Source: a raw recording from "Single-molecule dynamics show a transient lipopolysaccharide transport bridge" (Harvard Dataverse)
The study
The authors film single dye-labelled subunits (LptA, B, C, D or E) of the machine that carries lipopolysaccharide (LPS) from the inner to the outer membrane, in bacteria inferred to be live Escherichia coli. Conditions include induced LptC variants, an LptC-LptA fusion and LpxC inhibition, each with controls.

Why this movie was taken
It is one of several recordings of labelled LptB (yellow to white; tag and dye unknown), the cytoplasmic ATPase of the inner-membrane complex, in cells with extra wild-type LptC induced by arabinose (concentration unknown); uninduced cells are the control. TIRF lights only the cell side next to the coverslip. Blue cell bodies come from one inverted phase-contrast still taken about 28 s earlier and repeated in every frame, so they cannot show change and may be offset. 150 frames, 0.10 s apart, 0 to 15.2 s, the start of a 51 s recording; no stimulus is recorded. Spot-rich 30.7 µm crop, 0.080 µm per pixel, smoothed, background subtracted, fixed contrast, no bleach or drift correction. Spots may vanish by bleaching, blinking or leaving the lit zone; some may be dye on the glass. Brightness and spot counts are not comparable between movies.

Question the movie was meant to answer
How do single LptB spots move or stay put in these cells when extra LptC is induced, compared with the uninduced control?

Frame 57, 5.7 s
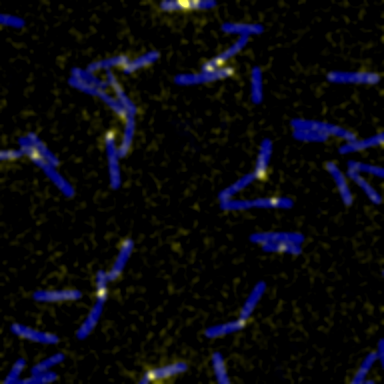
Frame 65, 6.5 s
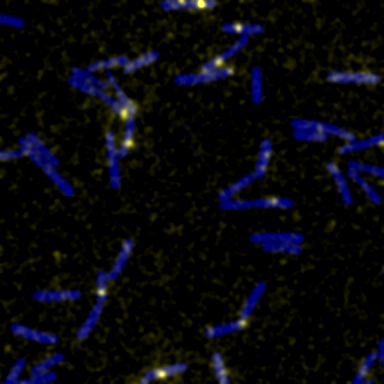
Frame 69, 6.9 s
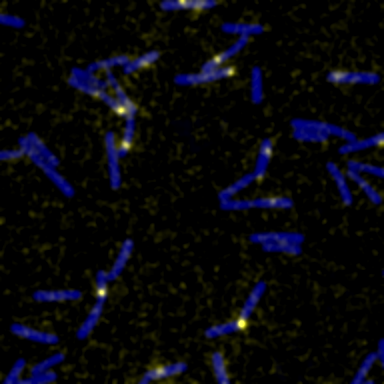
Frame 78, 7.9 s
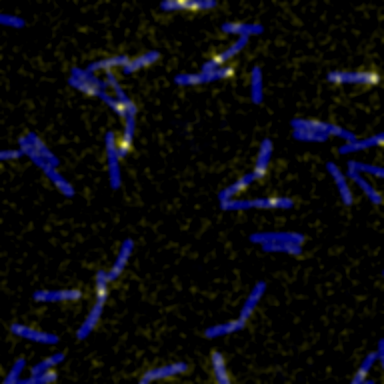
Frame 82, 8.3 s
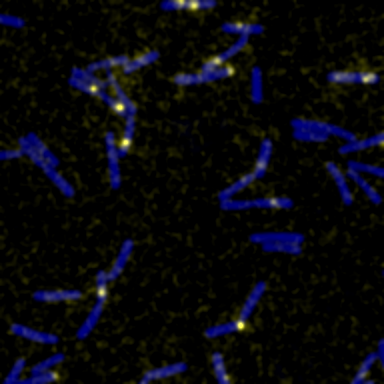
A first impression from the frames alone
Two stations near opposite ends of one cell are relit repeatedly by LptB that is confined but not fixed. Seen: from about 5.6-6.0 s compact LptB keeps appearing near the same two places. The upper bend is lit at 6.0-10.1, 11.2-12.5 and faintly at 13.9 s. The lower end is lit at 6.0-8.3, 9.9-10.9, 12.1 and 13.9-15.2 s. Across these episodes each stays within a few tenths of a micrometre, by eye. The stretch between them holds a clear compact spot only early on (about 0.9-1.7 and 3.0-3.9 s). Earlier notes treat each episode as a separate slow diffuser. Inference: this may be a third behaviour between bridged and free, with LptB held in a patch for seconds by pole or septum geometry, crowding, or a slowly roaming outer-membrane partner. One blinking confined molecule per site, or uneven TIRF depth along a bent cell, could look the same.

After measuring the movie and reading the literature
Two "stations" lie in two different cells
The two places where the transport protein LptB seemed to reappear at opposite ends of one bacterium lie, by the cell image, in two neighbouring bacteria, and the spots there wander much as slowly diffusing molecules would, although the shorter sightings cannot rule out a loose patch at the lower place.

Tests that could not be run come first: the full 51 s recording and a membrane dye were unavailable, and four of the five testable episodes are too short to tell free motion from a loose patch.

LptB is the ATPase of the machine that exports LPS. The first reader saw it light up again and again at two ends of one curved cell and proposed molecules held in patches, neither bridged nor free.

The relighting is real. Spots well above noise recur at an upper and a lower place, and static spots that hold within 26-40 nm rule out drift.

The premise of one cell fails. 77 of 77 upper detections are nearest the diagonal neighbour whose tip ends there, unchanged under the measured blue offset of about one pixel, and in frames 66-88 the spot moves up that neighbour. A reversed two-pixel offset would still leave 69 of 77, and the blue dip between the cells is shallow.

Confinement fails where it can be tested best. The long upper track, 47 detections, spreads without levelling to 0.24 µm² at 1.6 s, and patches up to 0.35 µm in radius reproduce its spread in at most 3% of simulations. One lower episode excludes patches up to 0.20 µm. The other three fit either model. All five match free diffusion at 0.035 µm²/s, a value from this same movie.

The lower end's recurrence is less settled. After frame 56, 53 of 63 detections in that cell lie in one quarter of its length. Four independent visitors would all choose that end with p of about 0.02, though that cut was made after seeing the data. Haze there is 1.4-1.8 times stronger, but this barely changes the expectation, and spots in the middle are easily bright enough to detect, so lighting alone is not the answer. One slowly moving, blinking molecule would stay in that end in about half of simulations; this is the simplest reading, but the molecule's identity is untested.

Relighting near an earlier site exceeds the random null in six of six movies, with and without induction, so it is not special to this cell or treatment; blinking and slow motion would give it, but so would real patches. In a side test 8 of 34 long tracks look flatter than free diffusion.

The source paper could not be opened. The nearest result read is confined TonB and FepA; new LPS does not appear at old poles. What remains is two cells read as one, plus one cell end where slow diffusion suffices and a loose patch is not excluded.

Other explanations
1. Loose patch (radius 0.27-0.35 µm) at the lower end only, from pole geometry, crowding or an outer-membrane partner. For: clustering p=0.02 under independent arrivals; short episodes cannot exclude it. Against: centres spread 0.7 µm; one slow molecule suffices. About 15%.
2. Uneven TIRF lighting alone. For: haze and spot brightness are higher there (amplitude 212-224 versus 164). Against: the middle is bright enough to show spots, and haze may itself be LptB. Under 10% as sole cause.
3. Several independent molecules visiting by chance. Against: p=0.02 (0.018 uniform, 0.023 haze-weighted), a cut chosen after seeing the data. KS over all six lower-cell episodes does not reject uniform (p=0.34). About 10%.
4. Stage drift or glass-bound dye: excluded.
5. Blue image offset causing wrong cell assignment: under 5%.

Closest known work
Nearest: PMC5147803 (passages opened). GFP-TonB confined within about 0.27 µm in the E. coli inner membrane and FepA within 0.18 µm in the outer. Same: single envelope proteins restricted to a few tenths of a µm. Differs: other proteins, ms to s time scales, a measured plateau. Left as new here: nothing established; only whether LptB has such patches is open.
PMC11898776 (passages opened): new LPS appears along the cylinder and at the septum, not at old poles, though LptD is present there. Differs: bulk labelling, no LptB tracking; gives no support to polar bridging stations.
PMC4276291 (passages opened): model membrane protein in TIRF, mobile foci without location bias; foci hold 30-70 molecules.
PMC12498426 (passages opened): in-vitro LptC-LptB2FG dynamics; cites the source paper.
PMC13742822 (opened, no match), PMC9972910, PMC11458178, PMC9374337 (abstracts only): structure, genetics or cytoplasmic diffusion.

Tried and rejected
First reading that a brighter lit zone explains the lower end: rejected as sufficient by a check. Threshold-25 localisation was swamped by cell haze. The MSD-ratio test was first read as evidence against confinement in all episodes; a check shows it has 6-31% power in the four short ones, so only the long track counts. KS on six episodes has low power. The relighting null of a check mixes broken tracks and touching cells. The reader's checks on the full 51 s and with a membrane dye could not be run. Could processing produce the pattern? The flat view of touching cells did make two cells look like one; the 15 s excerpt limits the number of episodes and so the apparent gaps along the cell; smoothing and static background subtraction cannot move spots by 0.5 µm (inference).

